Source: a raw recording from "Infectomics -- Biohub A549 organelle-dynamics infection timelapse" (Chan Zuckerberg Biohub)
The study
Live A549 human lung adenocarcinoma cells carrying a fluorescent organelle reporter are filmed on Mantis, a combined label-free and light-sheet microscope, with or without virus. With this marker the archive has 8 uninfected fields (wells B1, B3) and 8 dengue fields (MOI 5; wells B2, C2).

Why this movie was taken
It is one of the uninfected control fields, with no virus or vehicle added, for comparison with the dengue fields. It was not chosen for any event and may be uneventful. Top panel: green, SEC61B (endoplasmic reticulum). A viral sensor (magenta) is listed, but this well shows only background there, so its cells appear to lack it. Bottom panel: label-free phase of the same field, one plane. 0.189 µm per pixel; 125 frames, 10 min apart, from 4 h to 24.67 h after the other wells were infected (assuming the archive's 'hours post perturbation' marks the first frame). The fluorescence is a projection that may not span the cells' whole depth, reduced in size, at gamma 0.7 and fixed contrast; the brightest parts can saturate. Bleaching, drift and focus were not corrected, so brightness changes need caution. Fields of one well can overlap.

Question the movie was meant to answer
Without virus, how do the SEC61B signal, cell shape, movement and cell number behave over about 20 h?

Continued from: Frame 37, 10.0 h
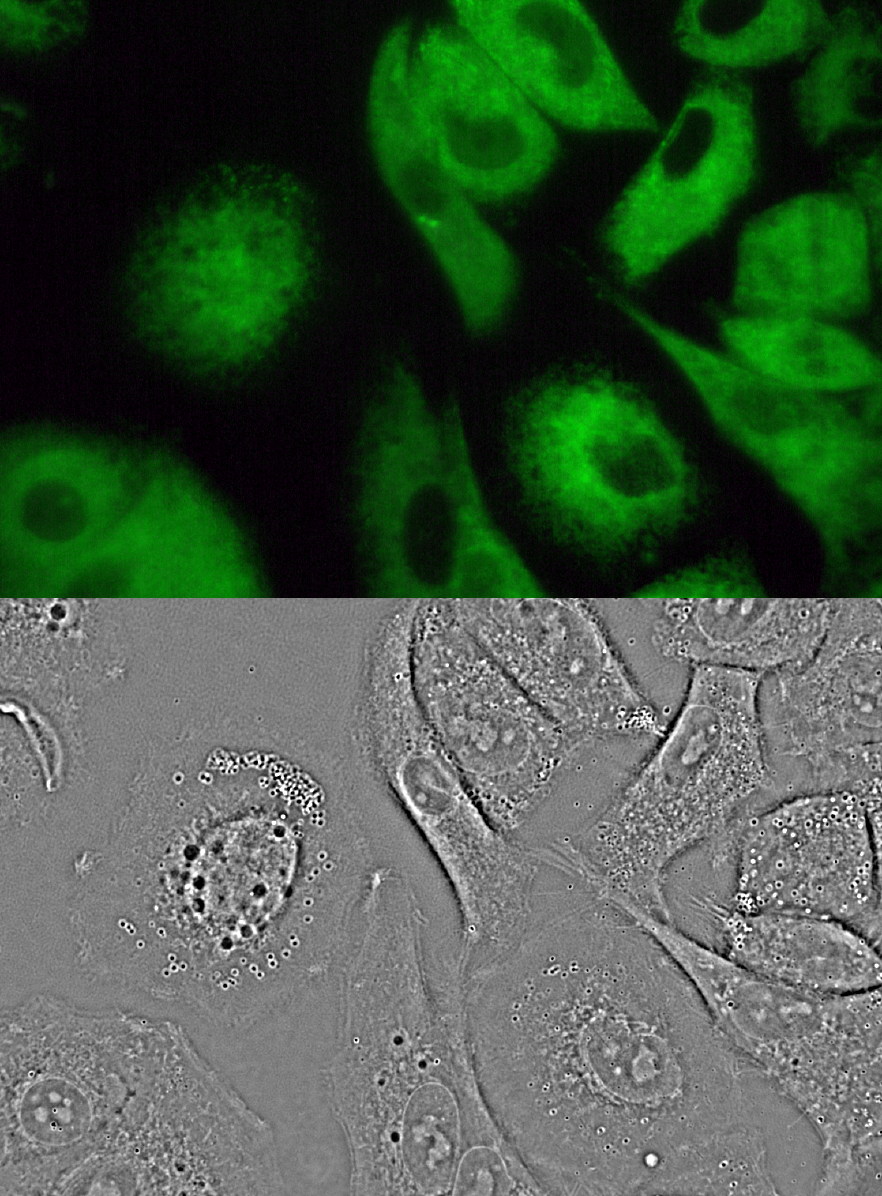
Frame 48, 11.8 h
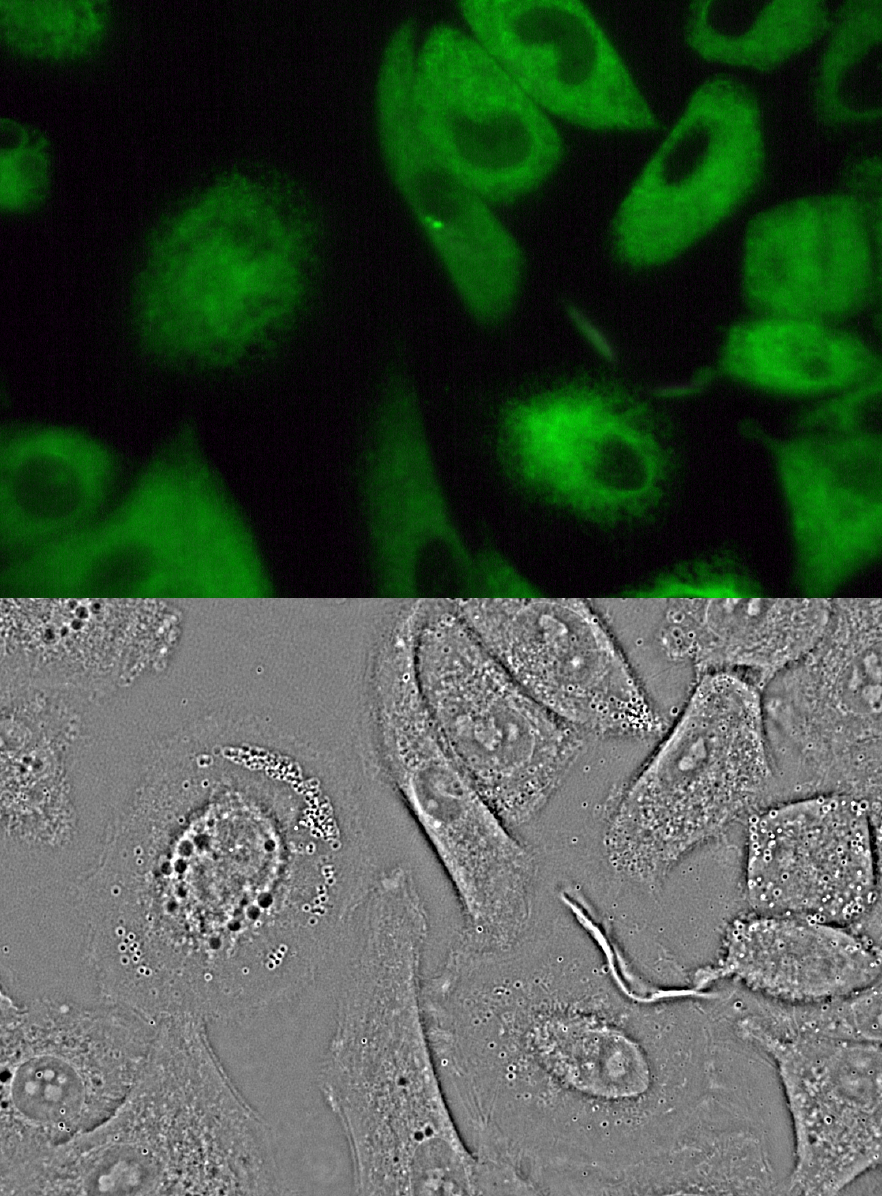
The oval-nucleus cell completes its rear retraction: its tail thins to a strand by 10.3 h and snaps back by 10.7 h, taking its SEC61B-labelled ER with it and leaving fine strands, probably retraction fibres. Slow stretching then rapid recoil fits rear adhesions resisting actomyosin pull until they fail. The shortened cell keeps a blunt, ER-filled end with a small knob, while the large flat cell's thin lamella borders the gap.

The elongated pair's nuclei shift toward the field's lower edge while the left cell's tip stays put, so body and front move independently. A flat cell at the left border contracts to a bright, ER-packed sliver at 10.8 h, disappears behind radial retraction fibres by 11.0 h, and re-enters from 11.3 h with a SEC61B-rimmed nucleus and a ruffling front by 11.7 h. It may have rounded, or even divided, just out of view; in either case cells crossing the border change the count here. No division or death is visible within the field.

The long, bright filament now crossing several cells is probably drifting, autofluorescent debris, since it glows weakly outside SEC61B's pattern and follows no cell's edge.

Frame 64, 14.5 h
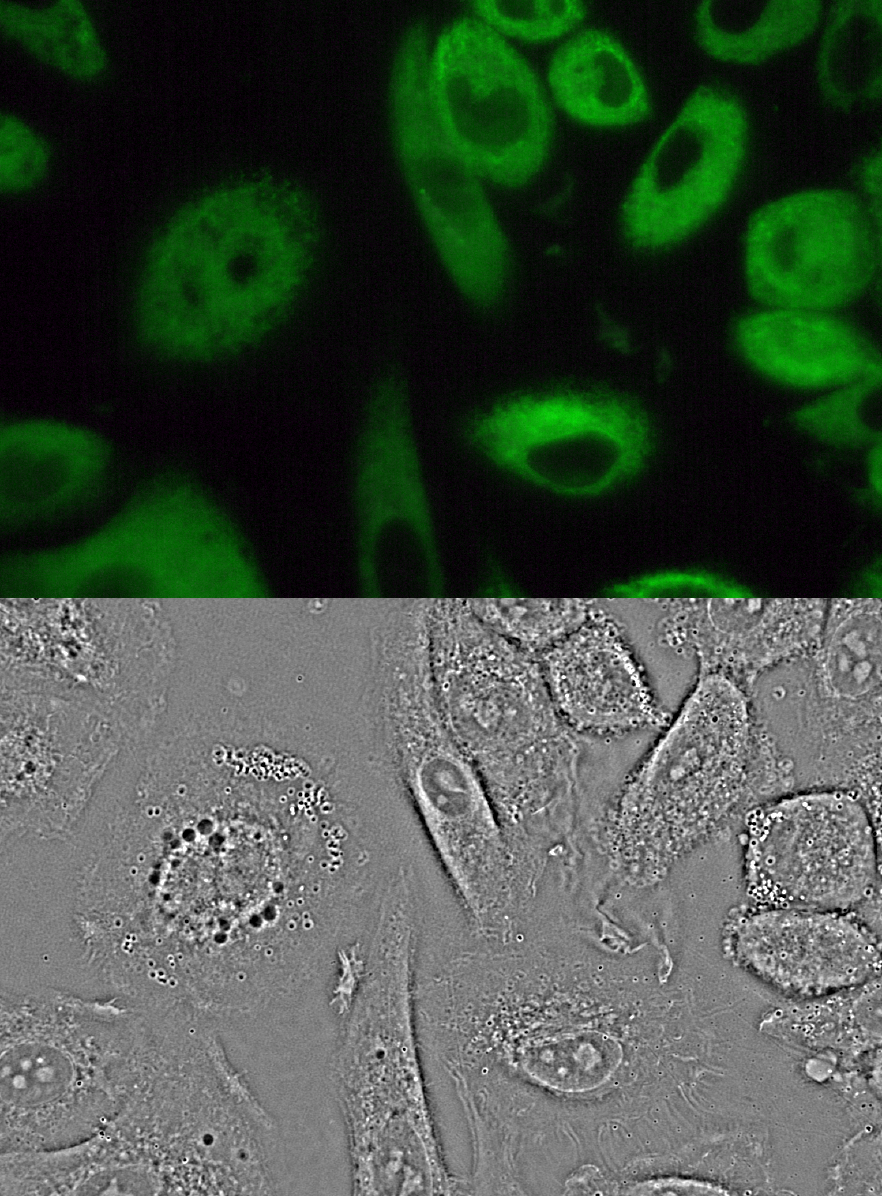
A cell at the top of the cluster probably completes mitosis, the first division here with both daughters in view. Still flat at 12.3 h with a SEC61B-poor nucleus, it is compact and smooth-edged by 12.7 h, with no clear nucleus. At 12.8–13.0 h SEC61B leaves a central patch clear, probably where chromosomes and spindle exclude the ER, and by 13.2 h two smaller cells share its place. Neither a chromosome plate nor the cleavage itself is visible, but the sequence fits mitotic rounding and cytokinesis in about half an hour. By 13.8 h SEC61B sharply rims a dark nucleus in the fully visible daughter, consistent with ER membranes having rebuilt the envelope. That daughter flattens only partly and regains a pointed contact with its neighbour.

The oval-nucleus cell abruptly leaves most of its territory between 14.3 and 14.5 h, when a bright, convex, SEC61B-filled margin appears at the field's edge; retraction or rounding just out of view is possible.

The large flat cell's nucleus turns, with dense ER along one side. It now looks like one smooth oval, favouring a single nucleus, though focus also changed. The isolated cell's two SEC61B-poor compartments return inside its vesicle ring, still unresolved.

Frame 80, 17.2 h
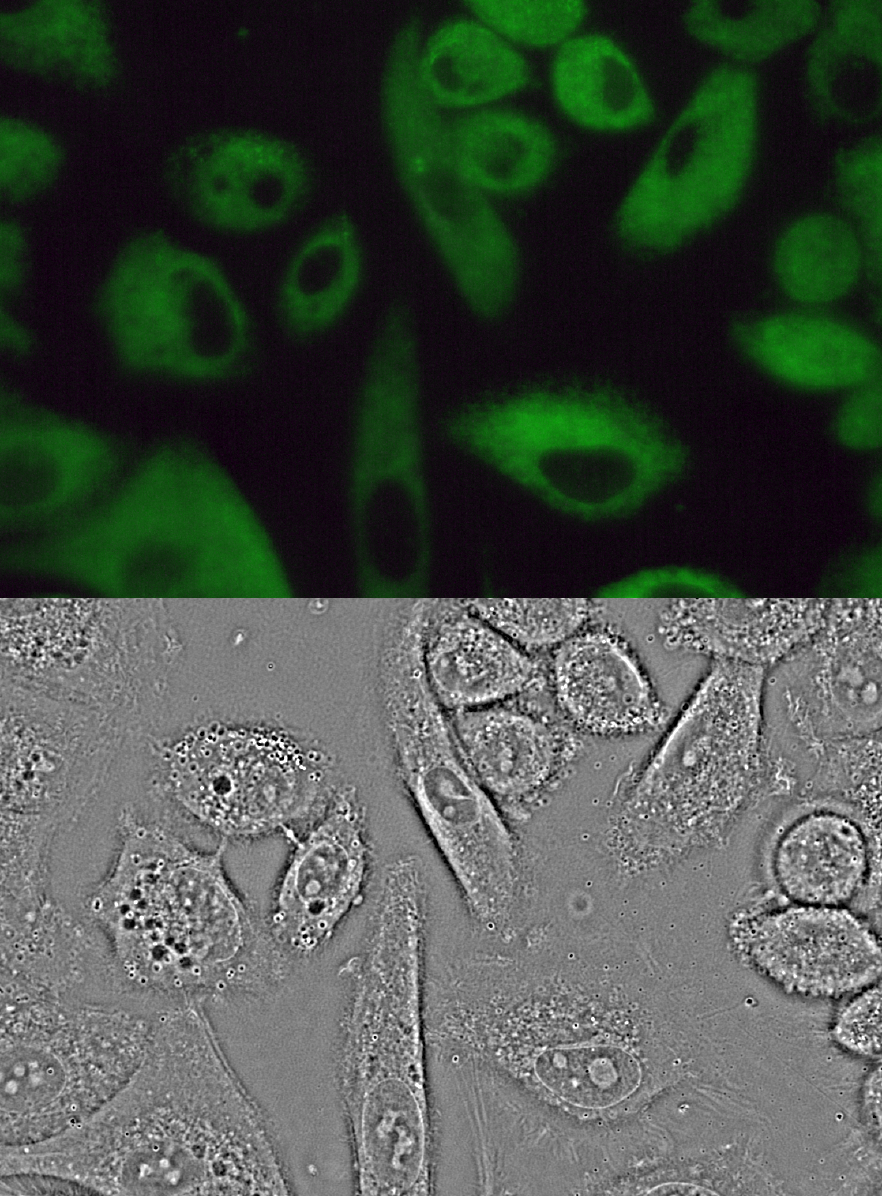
The isolated cell divides into three through what is almost certainly a tripolar mitosis. Still spread at 15.0 h, it is a sphere tethered by retraction fibres at 15.3 h. At 15.5 h SEC61B leaves a three-armed central region clear, matched by a Y-shaped figure in phase, as expected when chromosomes align between three poles; by 15.7 h the clear region has widened, probably at anaphase. By 15.8 h three blebbing cells replace it, each with ER around a dark nucleus by 16.0 h as they respread, so the blebs reflect cytokinesis rather than apoptosis. Thin bridges still join them at 17.2 h, probably around midbodies. Extra centrosomes, common in tetraploid or binucleate cells, would explain three poles and strengthen the two-nuclei reading without proving it. The daughters inherit unequally: one is larger, with most of the large dark vesicles, and chromosome shares are probably uneven too.

Two ordinary divisions run alongside. A cell against the slender cell near the top rounds by 15.5 h and is two cells with SEC61B-poor nuclei by 16.0 h. At the right edge, a wedge-shaped cell rounds onto retraction fibres at 16.7 h and gives two rounded bodies by 17.2 h. The compact block-like cell also rounds by 15.8 h and stays spherical, without a clear nucleus, suggesting prolonged mitosis, though detachment remains possible.

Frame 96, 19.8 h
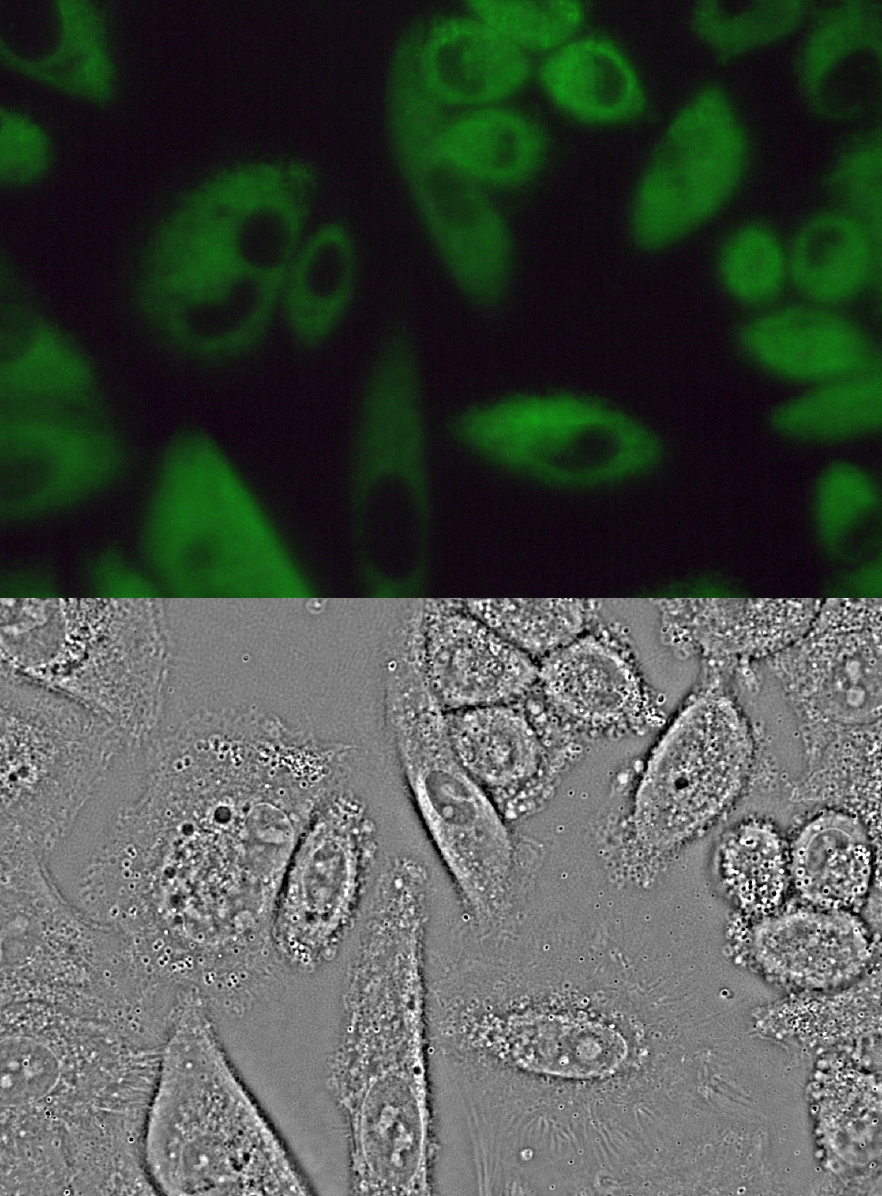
The isolated cell's three-way division partly reverses: two of its three daughters probably merge again as their incomplete cytokinesis regresses. Still linked by a bridge at 17.2 h, they touch broadly by 17.5 h, and by 18.0 h share one outline, with SEC61B continuous between two nuclei and no seam like that beside the third daughter. Their large dark vesicles now occupy one common region, arguing against mere overlap, although no plasma membrane marker confirms fusion. Failed cytokinesis during or after spontaneous tripolar mitosis also produces polyploid cells in MCF10A cultures [PMC13325660]. The outcome here is one binucleate and one small cell.

The spherical block-like cell blebs and cleaves at 17.5 h, about 100 minutes after rounding, which supports prolonged mitosis over detachment. Its two daughters are unequal in size, and both show SEC61B-rimmed nuclei by 18.2 h while staying round. The right-edge pair respreads from 17.3 h, the upper daughter regaining a pointed end, which confirms that both survive.

Between 19.5 and 19.7 h, the broad lower-left cell abruptly pulls away from its neighbour into a tapered body, leaving many parallel strands, probably retraction fibres. Its SEC61B level does not clearly change, so this is a change of shape and adhesion rather than of ER amount.

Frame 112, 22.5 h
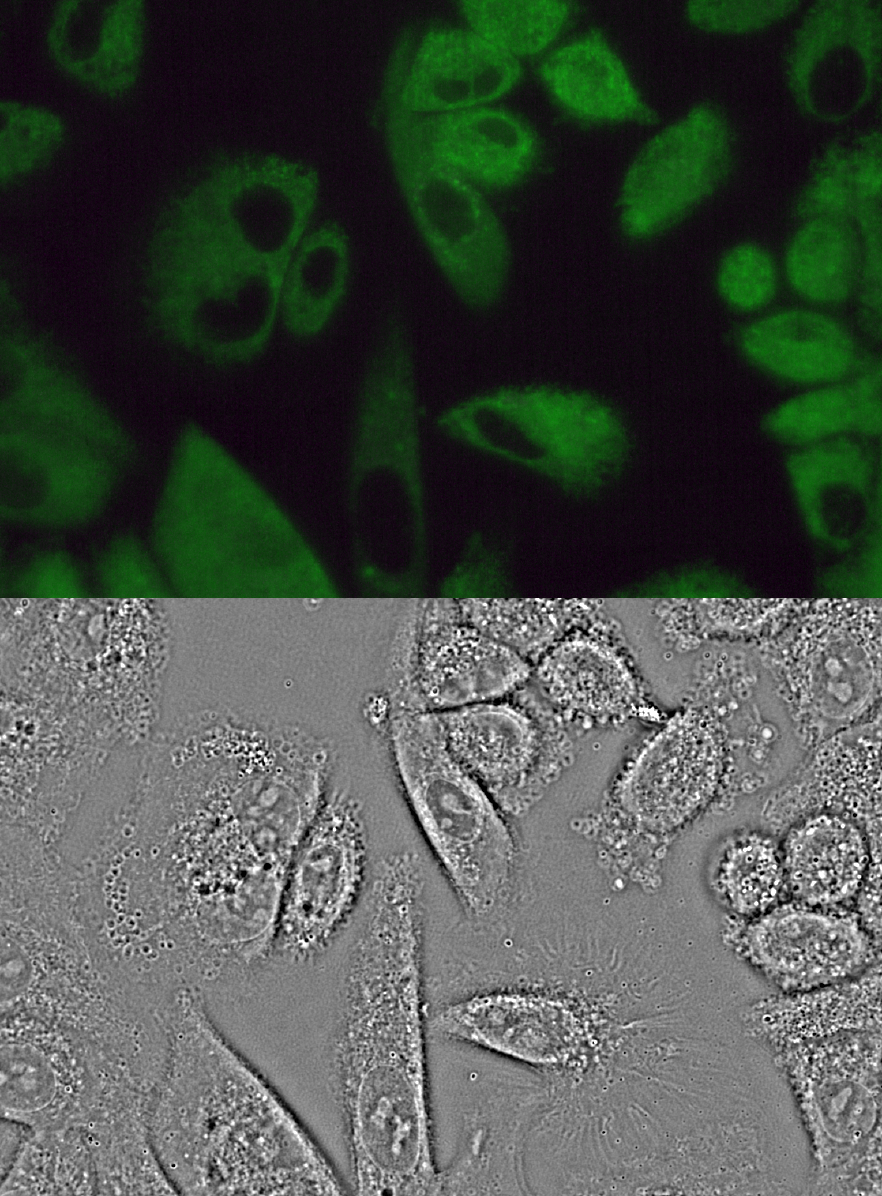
The large flat cell in the open gap, now lens-shaped, reverses its internal polarity. Its nucleus, at the end away from the slender neighbour until 20.3 h, is near mid-cell at 21.2 h and at the opposite, tapering end by 21.7 h, a shift of roughly 13 µm relative to the cell body, while dense SEC61B-labelled ER fills the end the nucleus left. Cytoskeletal forces and asymmetric adhesion probably drive this exchange. Radial strands lengthen around the ER-rich end, beyond the dense ER. A rear nucleus and broad ER-filled end suggest a new front with ribbed lamella, but the body barely travels, so the strands could instead be retraction fibres.

Another cell probably divides at the upper-left border. Still spread at 20.5 h, it is a sphere on retraction fibres at 20.7 h, blebs at 21.0 h, and by 21.2 h is a smaller, respreading cell with a SEC61B-rimmed nucleus; its sister would lie out of view.

The lower cell at the right edge flattens and broadens, while an ER-filled process enters from below at 21.7 h, so migration still changes the count. The binucleate cell keeps one outline and continuous ER around both nuclei, supporting lasting cytokinesis failure. The block-like cell's daughters remain rounded almost five hours after dividing, unlike the others, for unclear reasons.

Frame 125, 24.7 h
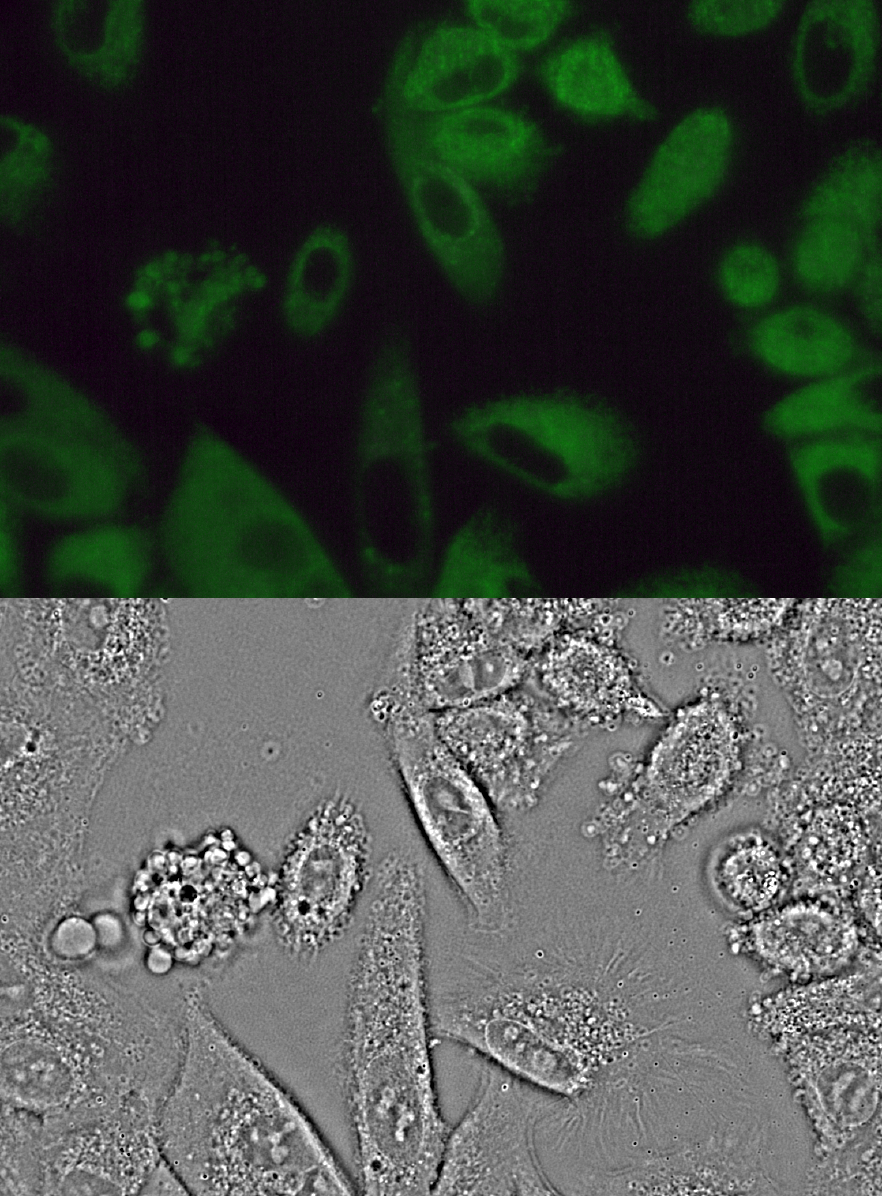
The binucleate cell dies, most likely by apoptosis, about eight and a half hours after its tripolar division. It still holds a broad, spread shape with two nuclei at 24.2 h, but ten minutes later it has collapsed into a blebbing ball. By 24.7 h SEC61B is broken into clumps and packed into many small blebs, with no recognisable nuclei. Larger, pale blebs carry little SEC61B, so they probably hold mostly cytosol. Unlike the brief blebbing at its division, no respreading follows in the last 20 minutes. Actomyosin contraction driven by caspase-cleaved ROCK1, which powers apoptotic blebbing elsewhere [PMC8087448], would fit, but no death marker is present. Uneven chromosome inheritance may have made the cell inviable, but it is not enough on its own: almost all daughters of spontaneous tripolar mitoses survive in MCF10A cells [PMC13325660]. Phototoxicity is another possibility. With no virus here, this is background death.

Its small sister stays intact with a SEC61B-rimmed nucleus, now free of the shared border. The lens-shaped cell flattens and widens without travelling, keeping its rear nucleus and radial strands. One of the block-like cell's daughters loses its sharp outline, suggesting late spreading; the other remains round.

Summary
The ER of these uninfected A549 cells, marked by SEC61B, forms the nuclear envelope and perinuclear membranes and thins toward the edge, reorganising as cells move and divide. From 4 to 7 h, spread cells mainly test their free edges, and ER enters protrusions that persist. From 7.2 to 10.7 h, the oval-nucleus cell shifts its nucleus and dense ER together, then snaps in its tail, which fits rear adhesions yielding to actomyosin.

Seven divisions are inferred between about 8.2 and 21.2 h: five with two or more daughters in view, and two at the borders with one. SEC61B-rimmed nuclei in daughters fit rebuilt nuclear envelopes. The isolated cell rounds at 15.3 h, shows a three-armed ER-free figure at 15.5 h and makes three daughters by 15.8 h; two probably re-fuse by 18 h. That binucleate product collapses at 24.3 h and has fragmented ER at 24.7 h, most likely through apoptosis. Its small sister remains intact. By 21.7 h the lens-shaped cell reverses the positions of its nucleus and dense ER without travelling.

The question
The movie answers this partly. Without virus, SEC61B keeps a broadly perinuclear pattern (4.0, 10.0, 17.2 h), changing with shape, division and death. Its brightness over the cells falls by about two-thirds, roughly half of it gone by 12–13 h, then more slowly. Two other control fields decline similarly, by about 55–60%, so bleaching or another imaging cause is likelier than ER loss, and focus shifts limit fine comparisons. Shape and movement are answered more clearly: cells protrude, retract, elongate and round up, but many barely travel (6.0, 10.0, 10.7, 19.8 h). Seven probable divisions (8.2–9.0, 12.7–13.2, 15.2–15.8, 15.5–16.0, 16.7–17.2, 15.8–17.5 and 20.7–21.2 h) and one death (24.3–24.7 h) add and remove cells, but migration across the borders prevents a true growth rate. One field cannot establish the control's typical behaviour, although dying cells also appear in the other control fields examined.

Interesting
First, the isolated cell's tripolar division, probable daughter fusion and death could link extra centrosomes to uneven chromosome inheritance. I am confident of the tripolar split and death, moderately of fusion, and unsure of the cause: spontaneous tripolar daughters often fail cytokinesis yet nearly all survive in MCF10A cells [PMC13325660]. Histone, centrosome and membrane reporters with a caspase sensor would test it.

Second, the lens-shaped cell, the former large flat cell, swaps its nucleus and ER ends while radial strands fan across territory it covered at 10.0 h. The swap is clear; whether the strands are retraction fibres or ribbed lamella is not. Actin, paxillin and membrane labels could distinguish these, and microtubule or myosin inhibition could test what drives the swap.

Third, many cells are more compact and granular at 17.2 and 24.7 h than at 6.0 h, and phase texture also coarsens in two other control fields, so the trend is not peculiar to this one. Crowding, nutrient depletion or light stress could contribute; I am fairly sure of the trend, not its cause. Unilluminated sister wells, varied light doses, medium replacement, and lysosome or lipid dyes would help.

